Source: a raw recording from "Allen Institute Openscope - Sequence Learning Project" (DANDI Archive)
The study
Head-fixed mice on a running wheel passively watch three 2 s natural movie clips (A, B, C) while two-photon microscopy images four visual cortical areas at two depths each. Random-order sessions come before and after training in the fixed order A-B-C. The study asks whether cortical neurons come to predict a learned sequence, and whether this is common to several areas.

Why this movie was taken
It is one excerpt of many, not chosen for what it shows. Awake male mouse 690567 (Cux2-CreERT2;Camk2a-tTA;Ai93), first A-B-C training session on record, repeats 430-440 of 500, 43 min in. Area LM, 179 µm deep. GCaMP6f in upper-layer excitatory neurons brightens when a cell fires. Left: fluorescence. Right: same field as dF/F against each pixel's median in this clip, black 0% to white +51%; flickering speckle is noise. There are 142 frames, about 0.42 s apart, each averaging 4 raw frames; 1.21 µm per pixel. Clips run back to back: A starts at -1.2, 4.8, 10.8 s and so on every 6 s, B and C 2 and 4 s after each A. Mean running speed is 11-45 cm/s from 3 to 21 s, otherwise 0-1. Motion-corrected by the authors, smoothed; averaging hides fast events, and lasting activity may be absorbed into the baseline.

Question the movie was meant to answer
Which cells change in brightness, when, and does this relate to the clips or to running?

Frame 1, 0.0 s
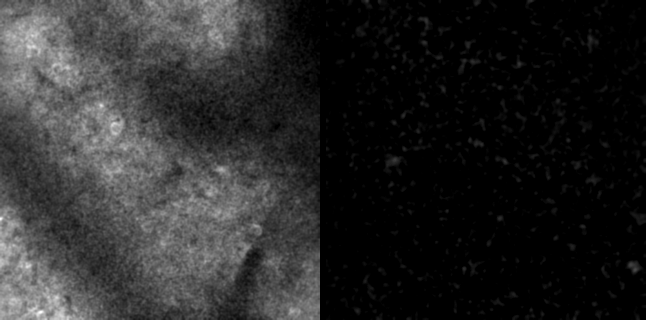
The tissue is upper-layer cortex of LM, a higher visual area that receives strong input from primary visual cortex. Its excitatory neurons carry GCaMP6f: spikes open voltage-gated calcium channels, calcium binds the sensor, and the cell brightens, then fades over several hundred milliseconds as calcium is cleared. A few somata appear as rings because the sensor fills the cytoplasm but is largely kept out of the nucleus; the haze between them is neuropil, the mixed dendrites and axons of many cells. The broad dark bands are probably shadows of blood vessels nearer the surface, and the short dark rod a vessel at or near this depth, so cells there are poorly sampled.

After roughly 430 repeats, the A-B-C order is very familiar. The recording can test whether cells fire at consistent times within the sequence, and whether running changes that. Running usually raises firing in V1, but in every mouse visual area examined, LM included, some cells rise with speed and others fall [PMC8967903].

Now the mouse is still and clip A is 1.2 s in, yet the population is close to its baseline. The dF/F map holds mostly speckle, with one faint patch left of centre and another near the right edge that might be weakly active cells. Visible rings alone do not mean firing, since resting GCaMP also fluoresces.

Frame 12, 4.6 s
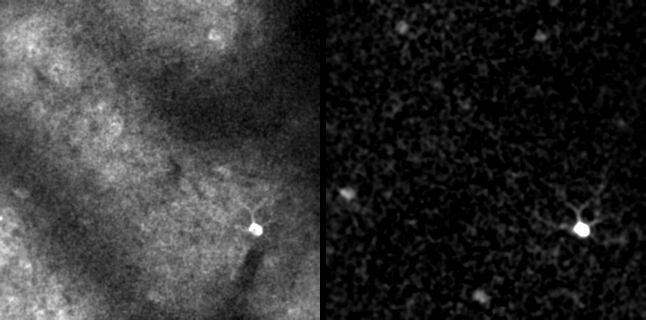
Firing in LM is sparse and passes from cell to cell, with no population-wide surge. As B replaces A, at 0.8 s, three somata flash, one near the right edge and two at the lower left, one of these on the bottom edge. Different cells follow in B, and at 2.5 s, 1.7 s into it, an elongated, two-lobed soma just right of centre fires before the next frame finds it silent. From 3.4 s, 0.5 s into C, an upper-right neuron and one left of centre are intense. The upper-right one is almost dim again by 4.6 s, as expected if a short burst ends and calcium is cleared.

Late in C, the neuron at the tip of the short vessel, a faint ring at the start, fires strongly, to about 80% above baseline. Its proximal dendrites light up with the soma, probably because back-propagating spikes open calcium channels along them; they show because they lie in the focal plane.

Running began near 3 s. The neuropil is about 4% brighter than at the start, but it had already risen by 1.7 s, so running is not clearly the cause. The strong responses in C could reflect the clip, locomotion or spontaneous firing; one repeat cannot separate them. Recurrence at the same clip phase would favour visual drive.

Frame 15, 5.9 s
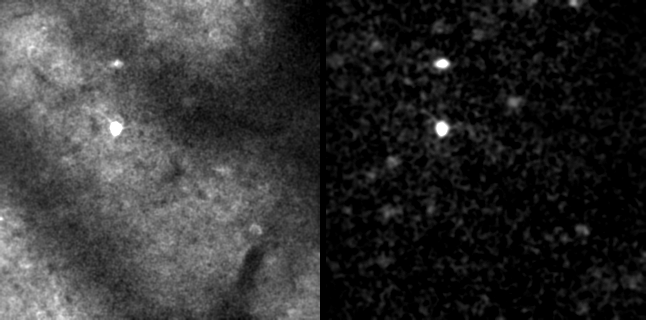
Activity passes to new cells as clip A replaces C at 4.8 s. The neuron at the vessel tip falls silent: its dendrites fade by 5.0 s while its soma is still bright, and by 5.9 s it is nearly a resting ring again. Thin dendrites probably clear calcium faster because they have more membrane per volume, though their weaker signal also sinks into noise sooner.

A lower-left cell flashes about 0.2 s into A and fades by the next frame. By 0.7 s an upper cell starts and strengthens, and about eight weaker somata join it briefly, mostly on the left. A neuron left of centre then jumps from near baseline to intense within one frame, probably a burst of spikes, with a short dendrite faintly visible.

The first frame, at almost the same phase of A, showed neither strong response. The mouse was still then and is running now, so locomotion may have raised gain, but ordinary repeat-to-repeat variability explains it equally well. The neuropil peaks about 3% above its median at 5.0 s and drops back, a small, brief swing compared with the strong cells.

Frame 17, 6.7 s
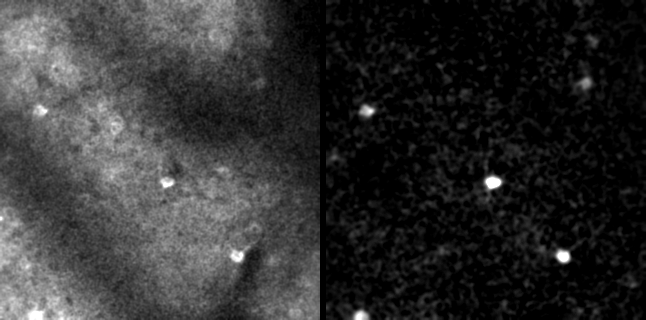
LM's activity turns over almost completely within 0.8 s, which suggests that each neuron contributes a brief burst before others take over. By 6.3 s, 1.5 s into A, the neuron left of centre drops from intense to weak and the upper cell dims with it. By 6.7 s the first is a resting ring and the second has gone. This fall suits spiking that stopped soon after 5.9 s, with GCaMP6f reporting the calcium being cleared.

A cell at the upper right is active at 6.3 s and nearly dim one frame later. Then somata at the left, near the centre, on the left flank of the vessel and at the bottom edge brighten together. The one beside the vessel is a neighbour of the vessel-tip responder, whose ring stays dim, so adjacent cells can fire at different moments.

This near-synchrony falls at the A-to-B switch, as did the flashes at 0.8 s, and the bottom-edge soma is the same cell both times. That repeat, once still and once running, begins to favour visual drive for this neuron, but averaging cannot separate late A from B onset. Running continues, and neuropil is close to its median.

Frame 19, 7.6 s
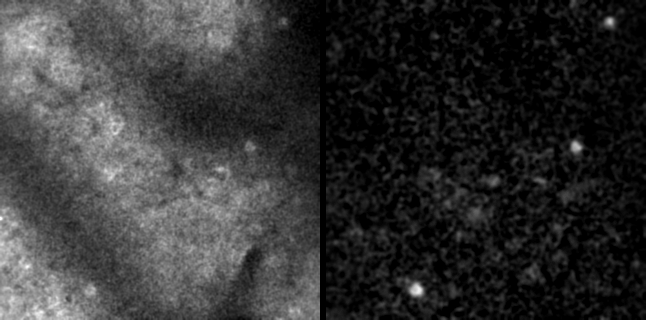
The four neurons that fired near the switch to B do not keep responding as B plays. By 7.2 s the left and bottom somata are almost at rest, and the one near the centre and the one beside the vessel are clearly dimmer. By 7.6 s only a trace remains near the centre. Because all four are already falling 0.4 s into B, their spiking probably ended around the switch. This favours drive from late A, or spontaneous firing, over a response to B's onset, though frame timing leaves some doubt.

Fewer, weaker cells take over. A lower-central soma brightens for one frame, an upper-right one appears at 7.2 s and persists, and cells at the right and lower left join by 7.6 s. Their modest dF/F probably reflects fewer spikes, or somata partly out of focus.

The mouse is still running, so locomotion is not holding these neurons in continuous activity. Faint central patches at 7.6 s barely exceed noise.

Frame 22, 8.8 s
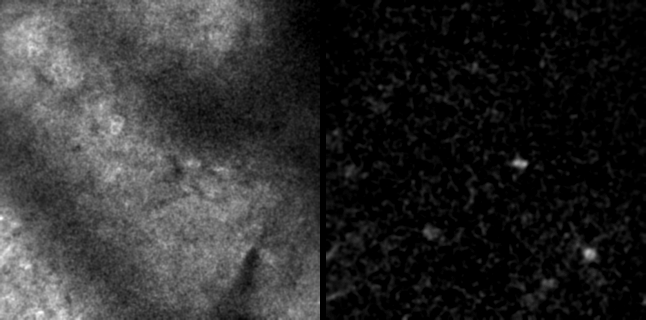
LM stays sparse through late B, with very few cells active at any moment. The upper-right and lower-left somata that were bright at 7.6 s are near baseline by 8.0 s, and the right-hand one is weaker and then faint by 8.4 s, so their spiking had probably stopped within B.

At 8.4 s, 1.6 s into B, the two-lobed neuron just right of centre jumps from baseline to intense, then drops steeply by 8.8 s. It is the cell that fired 1.7 s into the previous B, before running took hold, so a brief late-B drive that does not need running becomes plausible. Its shape could be one soma cut unevenly or two touching cells. A weak lower-right cell appears beside it in time and fades.

As C begins at 8.8 s, a soma on the right flank of the vessel becomes moderately bright, and a lower-central one only faintly. This is too close to the switch to credit C. The neuropil climbs through B to about 3% above its median at 8.4 s and drops within one frame at the switch. The swing is field-wide and small, so shared input, blood flow or a focus shift could each produce it.

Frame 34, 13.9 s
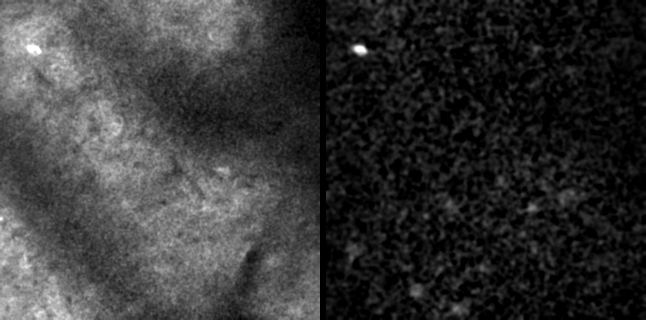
LM now repeats parts of its earlier pattern while other parts drop out. At 9.3 s, 0.5 s into C, the upper-right neuron fires intensely, the same cell and phase as at 3.4 s, this time with a soma touching it. It fades by 10.5 s, while the vessel-tip neuron brightens at the C-to-A switch as it did one repeat earlier, though only about a third as strongly. With cells matched by position, visual drive becomes more likely.

Clip A then fails to call up most of its group. At 11.8 s, 1.0 s into A, the neuron left of centre and the upper cell stay at rest, as does the late-A cell beside the vessel afterwards; a left-side soma at 11.4 s and the bottom-edge neuron at 12.6 s do fire on schedule. The mouse had slowed to about 11 cm/s and the neuropil dipped about 2% below its median, so lower arousal may have weakened this group, although one repeat proves nothing.

Another soma just below the upper-right one is bright at 10.5 s, dim at 11.4 s and strongest at 13.0 s, just into B, which suggests separate bouts of spiking. By 13.9 s it is nearly silent, an upper-left neuron fires intensely, and the neuropil is about 3.5% above its median.

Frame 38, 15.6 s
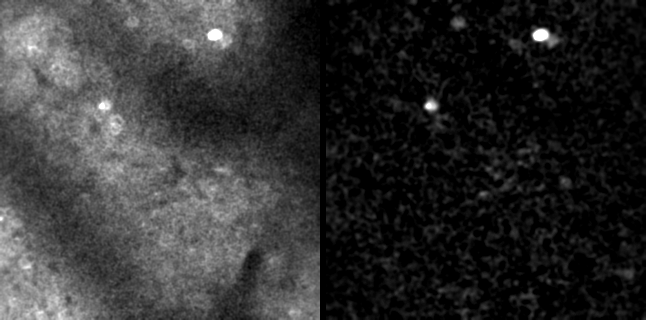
LM now shows its most consistent response. As C replaces B, the upper-right neuron jumps from baseline to intense by 15.1 s, 0.3 s into C, and stays intense at 15.6 s, probably because spiking continues. The same cell fired early in both previous C clips, so C's content is a likelier cause than spontaneous firing. Running was under way each time, and learned anticipation remains untested.

The two-lobed soma just right of centre brightens from 14.3 s, peaks at 14.7 s and is nearly gone by 15.1 s. It has now fired at the end of three successive B clips, at 2.5, 8.4 and 14.7 s, the first before running took hold. Left of centre, one neuron flashes at 14.3 s, then an adjacent one fires at 15.1 s and persists; this second cell also fired early in C at 3.4 s but was silent in the C between.

The upper-left neuron goes bright, nearly dim, then bright again by 14.7 s, suggesting two bursts, though brief focus shifts during running could mimic this. The neuropil stays about 2.5-3.5% above its median until 15.1 s and has sunk by 15.6 s. It outlasts any one cell's burst, so it could be a shared, weak drive, but blood flow or focus remain possible.

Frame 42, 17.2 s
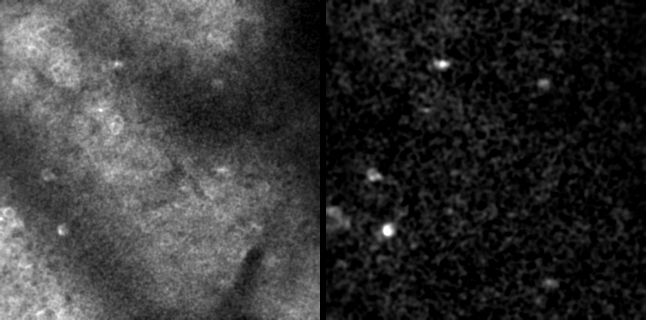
LM passes through a lull late in C, then recruits a new set of neurons around the return of clip A. The upper-right neuron falls from intense to a modest ring by 16.0 s, so its spiking had probably stopped about 1 s into C. The soma touching it is then the brighter of the two, though both are near rest by 16.4 s. A bottom soma left of the vessel flashes at 16.0 s, 1.2 s into C, and fades over the next two frames; it is not one of the cells that fired near the vessel before.

At the switch to A (16.8 s) several scattered somata brighten modestly, among them the vessel-tip neuron, now active at three successive C-to-A switches. By 17.2 s most have dimmed, while a lower-left cell becomes intense and the upper cell joins. Both are the cells that opened the A at 4.8 s and were silent in the A at 10.8 s, when the mouse ran more slowly. The lower-left cell was already rising at the switch, so anticipation and late-C drive remain open. Running has sped up again, and the neuropil is back about 2.5% above its median, a small rise that other causes could share.

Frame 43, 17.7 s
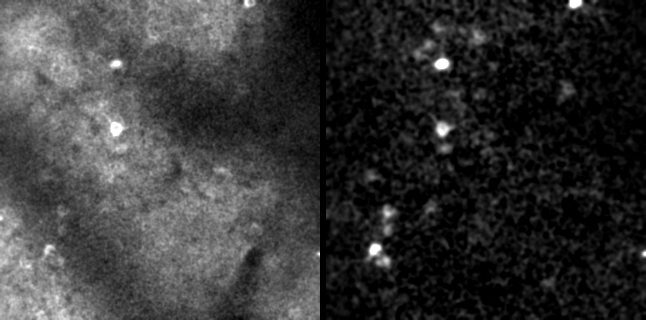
LM recruits its largest group of neurons so far about 0.9 s into A: about thirteen somata are active at once, and the order repeats that of the A at 4.8 s. In both, the same lower-left soma is bright early and then fades, the same upper cell strengthens, and the same neuron left of centre jumps from a resting ring to intense with short dendrites faintly visible. Drive by A's content is therefore more likely than chance firing. Fast running accompanied both, while the A between them, at about 11-21 cm/s, recruited few of these cells. A's content combined with a high-arousal gain would explain both, though three clips cannot establish it.

The lower-left cell falls to about a third of its peak within one frame, which suggests that its burst had ended around 17.2 s. Below it, an adjacent pair brightens, one cell much more strongly, while somata at the top and right edges also become intense. Weaker cells join near the upper cell. Activity remains confined to scattered somata, and the neuropil is about 3% above its median.

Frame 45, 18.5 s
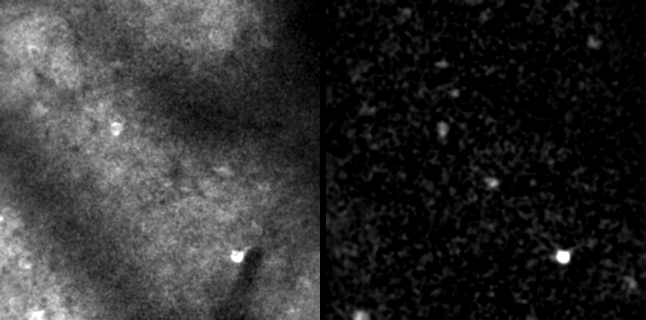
LM again replaces its mid-A group with a late-A group, so the repeat of the A at 4.8 s now extends through most of the clip. The edge somata and the lower-left pair lose most of their signal by 18.1 s, suggesting brief bursts. The upper cell is already dimming then, while the neuron left of centre brightens slightly further, probably from continued spiking. Both are weak by 18.5 s, near the phase at which they fell before.

At 18.5 s, 1.7 s into A, the neuron beside the vessel jumps from baseline to intense, with weaker signals near the centre and at the bottom edge. Three of the four cells active at 6.7 s therefore recur in the same places; the left one is barely above noise. This strengthens the case for late-A drive over chance. The bottom-edge neuron has now fired at every A-to-B switch, while the other two skipped the one at 12.8 s after slower running. Learned anticipation of B remains possible, because the fixed order cannot separate it from A's content. Running continues as the neuropil falls back toward its median.

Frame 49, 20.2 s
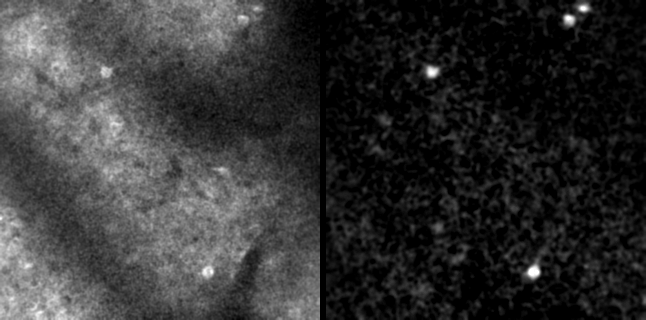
LM carries the late-A group only briefly into B, then passes activity to other scattered neurons. The cell beside the vessel still fires at 18.9 s, 0.1 s into B, with short dendrites faintly lit. By 19.4 s those dendrites are lost while the soma stays bright, and by 19.8 s it is dim, so spiking probably ended early in B. It outlasts its own response at 6.7 s, which was already dim 0.4 s into B, perhaps because this burst was longer or stronger. The bottom-edge cell also peaks at 18.9 s and fades.

At 19.4 s a lower-left soma brightens that also fired 0.5-0.9 s into each earlier B clip, a modest but regular early-B response. At 19.8 s two neurons near the centre, one with a short process, brighten for a single frame. By 20.2 s, 1.4 s into B, an upper cell, a top-right pair and a neuron left of the vessel are intense; the last was faintly active from 19.4 s. The late-B cell just right of centre is not yet firing. The neuropil is about 2% above its median again while running continues.

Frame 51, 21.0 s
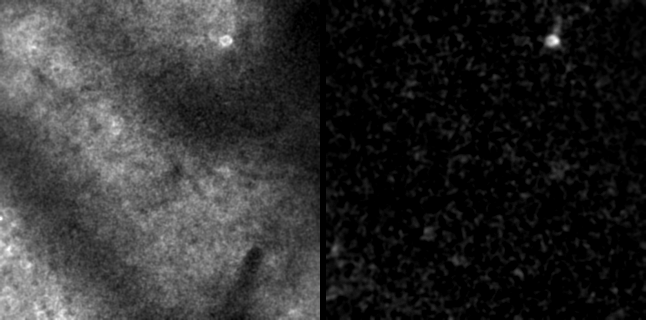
LM's late-B response recurs, but its early-C response passes to a neighbour. At 20.6 s, 1.8 s into B, the two-lobed neuron just right of centre fires and is gone by 21.0 s. It has now been active late in four consecutive B clips, three of them during running, which favours visual drive over chance.

At 21.0 s, 0.2 s into C, an upper-right neuron jumps from rest to an intense ring with a short dendrite above it. It is not the cell that opened the three earlier C clips, which is at rest now, but the soma touching it, which had joined at 9.3 s and 16.0 s. Two adjacent neurons therefore share a C preference yet fire independently, and even the most regular response so far can fail on a given repeat.

The earlier group's bursts had ended: the upper cell is almost at rest by 20.6 s, the one beside the vessel is weak, and both of the top-right pair fade by 21.0 s. The neuropil falls about 2% as running ends, which fits a small arousal-linked component, but a focus or brightness shift could explain that.

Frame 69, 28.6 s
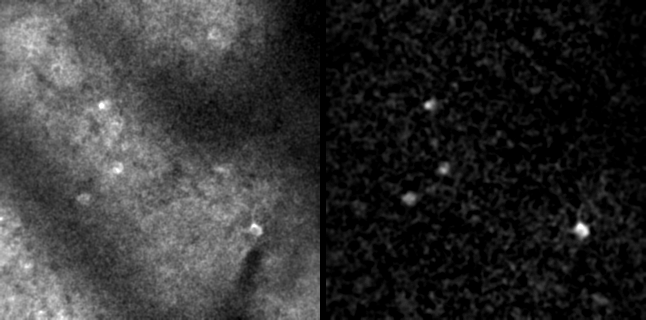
LM keeps firing on schedule after running stops, so locomotion is not required for strong, clip-timed responses. Late in C, at 22.3 s, a right-edge neuron fires intensely and a long dendrite lights up with it, probably through back-propagating spikes. It is much dimmer at 23.6 s, bright again at 24.8 s and only a trace by 26.1 s, which indicates at least two bouts. The vessel-tip neuron fires strongly at 22.7 s, again with dendrites, marking a fourth successive C-to-A switch, and a fifth follows at 28.6-29.0 s. Learned anticipation of A need not explain this: in a random-order session of the same field a day earlier, before training, this neuron also fired at the end of most C clips, whether A, B, C or grey followed.

The A beginning at 22.9 s recruits fewer cells than the fast-running ones. The neuron left of centre responds weakly at 24.0 s, while the upper cell and the one beside the vessel stay silent. That fits locomotor gain, but ordinary variability is possible. The bottom-edge neuron fires at 24.8 s as usual.

At 27.3 s, 0.4 s into C, the usual upper-right early-C neuron returns at full strength after skipping one repeat, now without running. At 28.6 s three weaker cells to the left accompany the vessel-tip soma.

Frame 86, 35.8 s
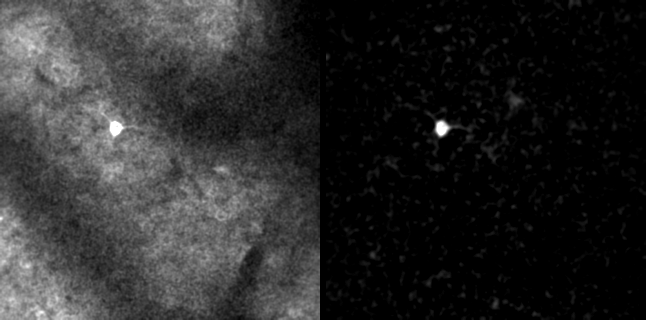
LM's mid-A response now repeats at full strength while the mouse is still. The neuron left of centre, a resting ring in between, fires intensely at 29.9 s and again at 35.8 s, 1.0 and 0.9 s into successive A clips. It is the same cell that fired about 1 s into A during fast running, at 5.9 and 17.7 s, and reached similar strength, so drive by A's content is more likely than chance and locomotion is not required. The upper cell and the one beside the vessel, its partners in the fast-running clips, do not join, so gain could still matter for them. A different partner does return: an upper-right neuron is intense at 30.3 s, 1.4 s into A, as in several earlier A clips. At 35.8 s dendrites light up on both sides of the left-of-centre soma, probably through back-propagating spikes.

B recruits few cells: a right-edge soma is modest at 31.1 s, and the two-lobed late-B neuron is barely visible near 32.4 s. At 33.2 s, 0.3 s into C, the early-C cell left of centre fires strongly, and the upper-right early-C neuron follows at about half its usual strength. The vessel-tip cell reaches a moderate peak at 34.9 s, right at the switch to A, so its timing holds while its strength varies.

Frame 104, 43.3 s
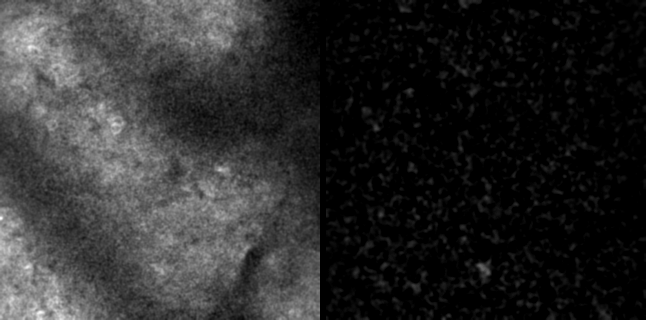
LM's mid-A response recurs for a third successive strong repeat without running: the neuron left of centre is bright at 42.1 s, 1.2 s into A, exactly where it fired at 35.8 s. It was still bright at 36.2 s, then at rest until 41.7 s, when it began to rise. It is therefore a slightly later and smaller burst, probably with fewer spikes, and by 43.3 s it is a resting ring.

Two other timings also return. The upper-right early-C neuron, in its usual place, rises at 39.1 s, is intense at 39.5 s and still bright at 40.0 s. The vessel-tip neuron fires strongly at 40.8 s, right at the C-to-A switch, its seventh in a row. Two left-side somata are also active then, one of them already seen at 6.7 and 10.5 s. The bottom-edge neuron nearly misses the A-to-B switch at 36.9 s and is moderate at the one at 42.9 s.

B recruits little: a left-side cell is clear at 37.4 s, and faint patches follow at 43.3 s. The two-lobed late-B neuron stays at rest at 38.3 and 38.7 s, spanning its usual phase, so it truly failed. It has weakened since running ended, as lower arousal or slow adaptation could explain.

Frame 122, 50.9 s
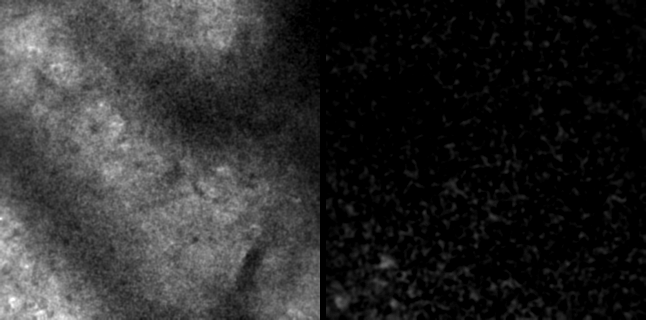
LM stays sparse while the mouse is still, with several recurring timings and some informative failures. The two-lobed late-B neuron is silent at 44.6 s but shows its two lobes faintly at 50.5 s, 1.6 s into B. Its timing is kept while its size is well below the running-time bursts, which fits weaker gain, although slow adaptation is possible.

The upper-right early-C neuron is intense at 45.4 s, 0.5 s into C, together with the early-C cell left of centre, and gone by 46.3 s. The vessel-tip neuron peaks at 46.7 s, just before the C-to-A switch, and is fading at 47.1 s.

The neuron left of centre fires strongly at 48.0 s, 1.1 s into A, leaving only a trace at 48.4 s: a fourth successive A without running. The late-A upper-right neuron then fires at 48.4 s, as it did at 30.3 s, but the running-time late-A cells near the centre and beside the vessel do not join, and the bottom-edge neuron skips this switch to B.

No soma stands out at 49.6 s. A lower-left cell brightens as C begins at 45.0 s and, more weakly, at 50.9 s. The neuropil jumps about 4% for one frame at 45.0 s with no running, so such swings do not need locomotion.

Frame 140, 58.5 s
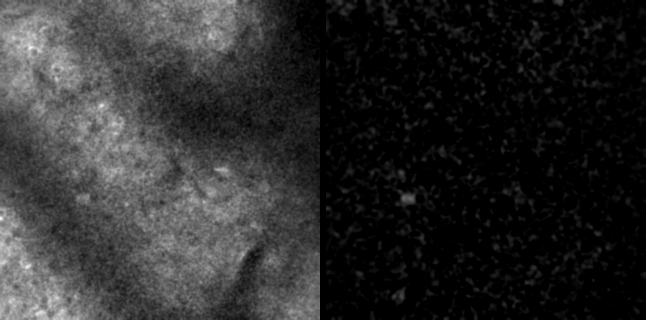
LM now recruits its largest simultaneous group since running stopped, around the B-to-C switch at 56.9 s. A lower-left cell and a few near the centre are already active at 56.8 s, and at 57.2 s about nine scattered somata are, the strongest at the upper right and lower left. None stood out at 56.0 s, and nearly all are at rest by 58.5 s. Several have a history here. The upper-right and left-of-centre cells are the regular early-C pair, and the lower-left cell fired at both previous B-to-C switches, so clip timing explains part of the event. Others are new, and a spontaneous surge or a shift in arousal may have added them.

The clip-locked cells vary in strength. The early-C upper-right neuron is weak at 51.3 s and strong from 57.2 s. The vessel-tip neuron is moderate at 52.6-53.0 s, yet silent at 58.5 s, 1.7 s into C. The neuron left of centre gives only a weak response at 53.9 s, 1.0 s into A. The bottom-edge neuron fires at 54.7 s at the usual A-to-B switch. A left-side soma fires at 53.4 s, 0.5 s into A, as it did early in most A clips, and is gone by 54.7 s.

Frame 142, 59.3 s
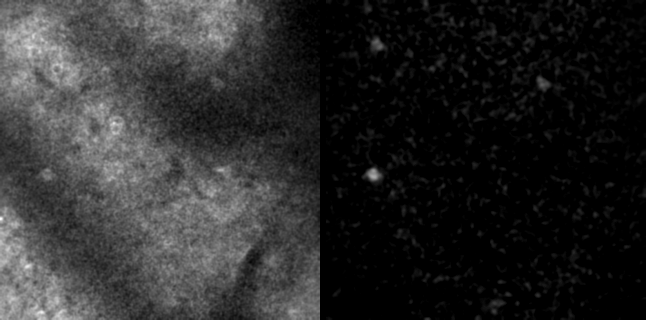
LM ends the clip as it began, with a few scattered neurons taking brief turns while the mouse is still. The left-side soma still modestly bright late in C has sunk into the background by 58.9 s, as A begins, when no cell stands out. By 59.3 s, 0.4 s into A, another left-side neuron jumps from baseline to strong dF/F, with weaker somata at the upper left and upper right. It is the same cell that fired 0.5 s into the previous A and early in most A clips before, so early-A drive is likely, though its strength varies widely.

The vessel-tip neuron stays silent across this C-to-A switch, its first miss after nine successive responses. A single failure shows ordinary variability in a cell that is otherwise one of the most regular here. The neuron left of centre is still a resting ring, as expected before its usual phase near 1 s. Recurrence in the fixed order cannot by itself show learned prediction, because order and content never separate here.

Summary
LM's upper layer works here as a sparse, clip-timed relay: scattered excitatory neurons spike briefly, calcium enters, GCaMP6f brightens, and within about a second most rest while others take over. Many cells return at the same phase of the 6 s cycle. An upper-right neuron fired early in C in nine of ten repeats, and a neuron at a vessel's tip fired at nine of ten C-to-A switches. A bottom-edge neuron fired at eight of ten A-to-B switches, and a neuron left of centre about 1 s into A in six of ten, plus two weak responses. A two-lobed cell fired late in B, strongly until 20.6 s and weakly or not at all afterwards. Fast running coincided with the largest A groups, about 20 cells in the clips at 4.8 and 16.9 s against 7 in the slower-running one between and 3-10 in the still ones after. Neuropil averaged under 2% brighter during running, with swings as large at rest.

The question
The movie shows clearly which cells changed and when, and that many are tied to the clips. Of the 60 most often active cells, 36 repeated their timing better than shuffled repeats at the true 6 s period, and none did at four wrong periods. Some background patches also locked weakly (3 of 60), so small responses are less certain. Running is not required: the early-C, vessel-tip and left-of-centre cells fired as strongly at rest. It may add gain for some cells, since an upper cell and one beside the vessel fired only in the two fast-running A clips, and about 3.8 cells were active per frame while running against 1.6 otherwise. One bout early in the clip cannot separate running from arousal or slow adaptation, and running tuning in LM is mixed [PMC8967903]. Learned prediction cannot be tested within this fixed order. In a random-order session of this field a day earlier, the vessel-tip neuron fired at the end of five of six C clips, whichever stimulus followed, so its response does not need anticipation of A.

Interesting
1. Timing held while strength varied: the vessel-tip neuron ranged from about 25% to 80% above baseline at the same phase. In V1, movie responses are likewise brief episodes, stable in time but not in gain, across weeks [PMC8397750]. I am confident of the pattern; arousal is only one possible cause. Pupil and speed regressions over all 500 repeats would test it.

2. Neighbours can share or split roles. Two touching upper-right cells both preferred early C, yet at 21.0 s one replaced the other, while adjacent cells by the vessel fired at different switches. Intermixed tuning with weak local clustering, known in V1 [PMC4974656], would explain this. The identities are clear; the cause is a guess. Correlation against distance for all cells would test it.

3. Dendrites brightened with strongly active somata (4.6, 22.3 and 35.8 s) and, at 5.0 and 19.4 s, lost signal first. Back-propagating spikes with faster dendritic clearance could explain this. The co-activation is clear; the clearance difference is uncertain, because weak signals reach noise sooner. Faster imaging of single dendrites with evoked spikes would separate these.

